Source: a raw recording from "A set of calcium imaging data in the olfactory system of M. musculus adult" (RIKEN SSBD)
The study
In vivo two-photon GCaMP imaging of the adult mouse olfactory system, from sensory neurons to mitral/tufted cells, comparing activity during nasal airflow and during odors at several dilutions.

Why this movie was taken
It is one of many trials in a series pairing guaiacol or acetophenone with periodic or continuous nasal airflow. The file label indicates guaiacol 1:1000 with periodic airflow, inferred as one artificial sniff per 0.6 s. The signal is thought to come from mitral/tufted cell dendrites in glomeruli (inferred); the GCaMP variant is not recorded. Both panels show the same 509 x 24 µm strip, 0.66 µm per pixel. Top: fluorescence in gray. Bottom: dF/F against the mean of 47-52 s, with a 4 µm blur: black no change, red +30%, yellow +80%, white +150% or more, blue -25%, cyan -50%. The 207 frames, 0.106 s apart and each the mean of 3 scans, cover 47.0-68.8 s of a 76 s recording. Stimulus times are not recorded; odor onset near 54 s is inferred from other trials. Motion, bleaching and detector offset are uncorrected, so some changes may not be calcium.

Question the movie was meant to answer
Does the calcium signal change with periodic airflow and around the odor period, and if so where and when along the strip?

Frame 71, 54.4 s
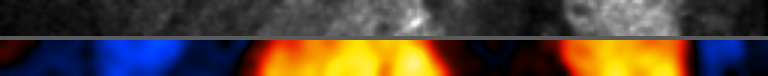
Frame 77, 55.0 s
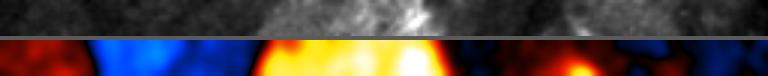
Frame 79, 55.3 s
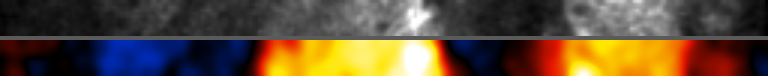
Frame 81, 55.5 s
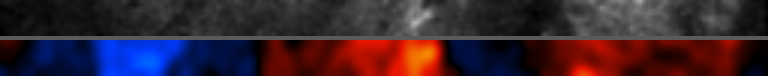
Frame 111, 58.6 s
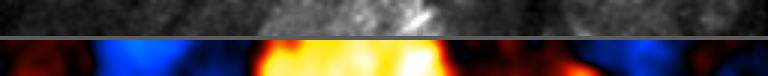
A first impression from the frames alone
Odor response and airflow response fade together, with the undershoot starting during odor. Seen: peaks step from near or above 150% to about 65%, 35% and 25%, and by 58.6 s the tufts already sink about 15% below their mean between pulses. After 60.4 s they lose the airflow peak and stay 10-20% below, then partly regain it from about 64.5 s with its late phase. Inference: joint loss and slow joint return would be expected if the same sensory axons carry both signals and odor cross-adapts the airflow response. The middle group gains airflow response over the same seconds, so cross-adaptation and cross-sensitization would occur side by side. Built-up local inhibition or release depression remains possible.

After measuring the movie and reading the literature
Strong odor response, then lost airflow rhythm
In one field of the mouse olfactory bulb, patches strongly excited by a smell mostly lost their small rhythm to plain air pulses for several seconds afterward, apart from one group that may still have been sensing leftover smell.

What cannot be settled comes first. No sensory axon or release signal was recorded, so the site of the effect is untested, and odor is never repeated, so its 'joint return' with the airflow response cannot be judged.

What is seen: before odor, the far glomerulus follows each artificial sniff with a small calcium rhythm. During guaiacol its response starts very large and declines, with a time constant near 4 s after the first peak. Afterward the airflow rhythm falls from 0.160 to 0.039 of baseline, within noise, then returns to 0.142 at its original phase while mean fluorescence is still about 10% low. The same analysis would have recovered an intact rhythm, and averaging three scans removes only 5% of it. The excerpt ends at 68.8 s, so full recovery is unseen. The reader's peak steps came from off-peak frames, and the 58.6 s dip is no deeper than a pre-odor trough; undershoot during odor is clearer in the continuous-air trial.

Across three periodic-air trials, all five fading region-trials lose the rhythm, to 0.03-0.25 of its earlier size. But fading is not required: the left edge region loses it in both acetophenone trials without fading. Strong odor excitation is the better predictor: 7 of 10 strongly driven region-trials lose the rhythm, against 0 of 8 weak ones below 0.3. These cut-offs were chosen after seeing the data, and everything comes from what appears to be one field in one animal.

Two regions resist this reading. The middle group is strongly driven yet its rhythm rises in three of three trials. After acetophenone it pulses about 11 times more strongly than before at a phase shifted by 128-143 degrees, while a neighbor keeps its timing. That looks like residual odor, which could mask a loss; for guaiacol the phase gives no such help. The right-hand glomerulus is weakly driven yet drops to about half in three of three trials, as local inhibition could produce. The far glomerulus also re-emerges after acetophenone at the middle group's phase and above its old size, so residual odor may prolong its silence.

I infer use-dependent loss of a drive shared by odor and airflow, about 60%. Placing it in the nose is about 35%: odorant receptors are reported to support mechanosensitivity (title only), but bulb output can adapt more than input. The nearest paper opened shows odor-to-odor cross-habituation attributed to the nose. What remains as new is odor-to-airflow loss over seconds; the probable source paper could not be read.

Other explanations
1. Bulb inhibition or depressed transmitter release. FOR: only dendrites are imaged (itself inferred); mitral/tufted output adapts more than input (PMC8474650); the weakly excited right glomerulus loses about half its rhythm in 3 of 3 trials; the left glomerulus drops 38% in mean and from 0.321 to 0.136 in amplitude at once during guaiacol. AGAINST: the near-complete losses sit in strong odor responders. About 35%.
2. Residual odor keeping the glomeruli silent. FOR: after acetophenone the middle group pulses at about 11 times its airflow amplitude at a phase shifted by 128-143 deg while the left glomerulus's phase moves by no more than 10 deg; the far glomerulus later re-emerges at the middle group's phase and above its old size (95 versus 79 deg, 4 versus 2 deg; 0.513 versus 0.185 before in trial 51). So acetophenone gives no evidence of airflow recovery. AGAINST as the whole account: the guaiacol rhythm returns at its original phase. May contribute, about 50%; not exclusive.
3. Mitral/tufted depolarization block: possible at acetophenone onset, where pulses fuse; unlikely during gradual guaiacol decline. About 5%.
4. Drift, bleaching, display or averaging artefact: <3%. Texture correlation 0.97-0.99 after odor, shift <=1 display pixel; other regions keep their rhythm in the same frames; 3-scan averaging removes only 5% of a 1.67 Hz rhythm.
5. Cross-sensitization of the middle group: the rise is real; residual odor is at least as likely.

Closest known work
NEAREST OPENED: PMC4585128 (passages read): after 30 s odor, glomerular responses habituate, cross-habituate to a similar odor, and nerve stimulation is spared, pointing to the nose. Same: cross-adaptation after odor. Differs: odor to odor, over minutes. Left as new: odor to airflow rhythm, over seconds, region by region.
PMC8474650 (passages read): mitral/tufted output adapts to repeated odor more than sensory input. Differs: no airflow response in the passages read.
PMC3027679 (passages read): airflow-driven mitral/tufted rhythm in rat; no adaptation of it in the passages read.
PMC7378796 (passages read): sniff-locking in sensory axons and bulb neurons; no post-odor loss in the passages read.
PMC13116878 (passages read): basal glomerular activity partly airflow-driven; no cross-adaptation in the passages read.
PMC7335155 (passages read): odor-odor antagonism in sensory neurons; no airflow rhythm.
PMC8127944 (opened with keywords only, no match): not informative.
PMC4299258 (Connelly 2015; tried, not open): title says odorant receptors underlie mechanosensitivity.
Grosmaitre 2007: searched, not returned; known by citation only.

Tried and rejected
My first conclusion that loss follows fading rather than response size: the left edge region contradicts it in 2 of 2 acetophenone trials. Column correlations of loss with odor decline (rho 0.71 and 0.91): columns within a glomerulus are not independent, so they carry little weight; first-peak size did not predict loss across guaiacol columns (rho 0.15), because of the middle group. Reader's 65/35/25% steps: off-peak sampling. Undershoot at 58.6 s as proof: equals an ordinary pre-odor trough. Apparent +30 deg phase drift: came from fitting at 1.675 instead of 1.67 Hz, gone in a check. 'Joint return': untestable. Acetophenone return as airflow recovery: wrong phase and too large. Undershoot as a mark of fading glomeruli only: rejected, the non-fading middle group undershoots by 10-13% colour in continuous air. Lack of airflow pulses as cause of the undershoot: it occurs in continuous air. Drift, saturation, averaging.

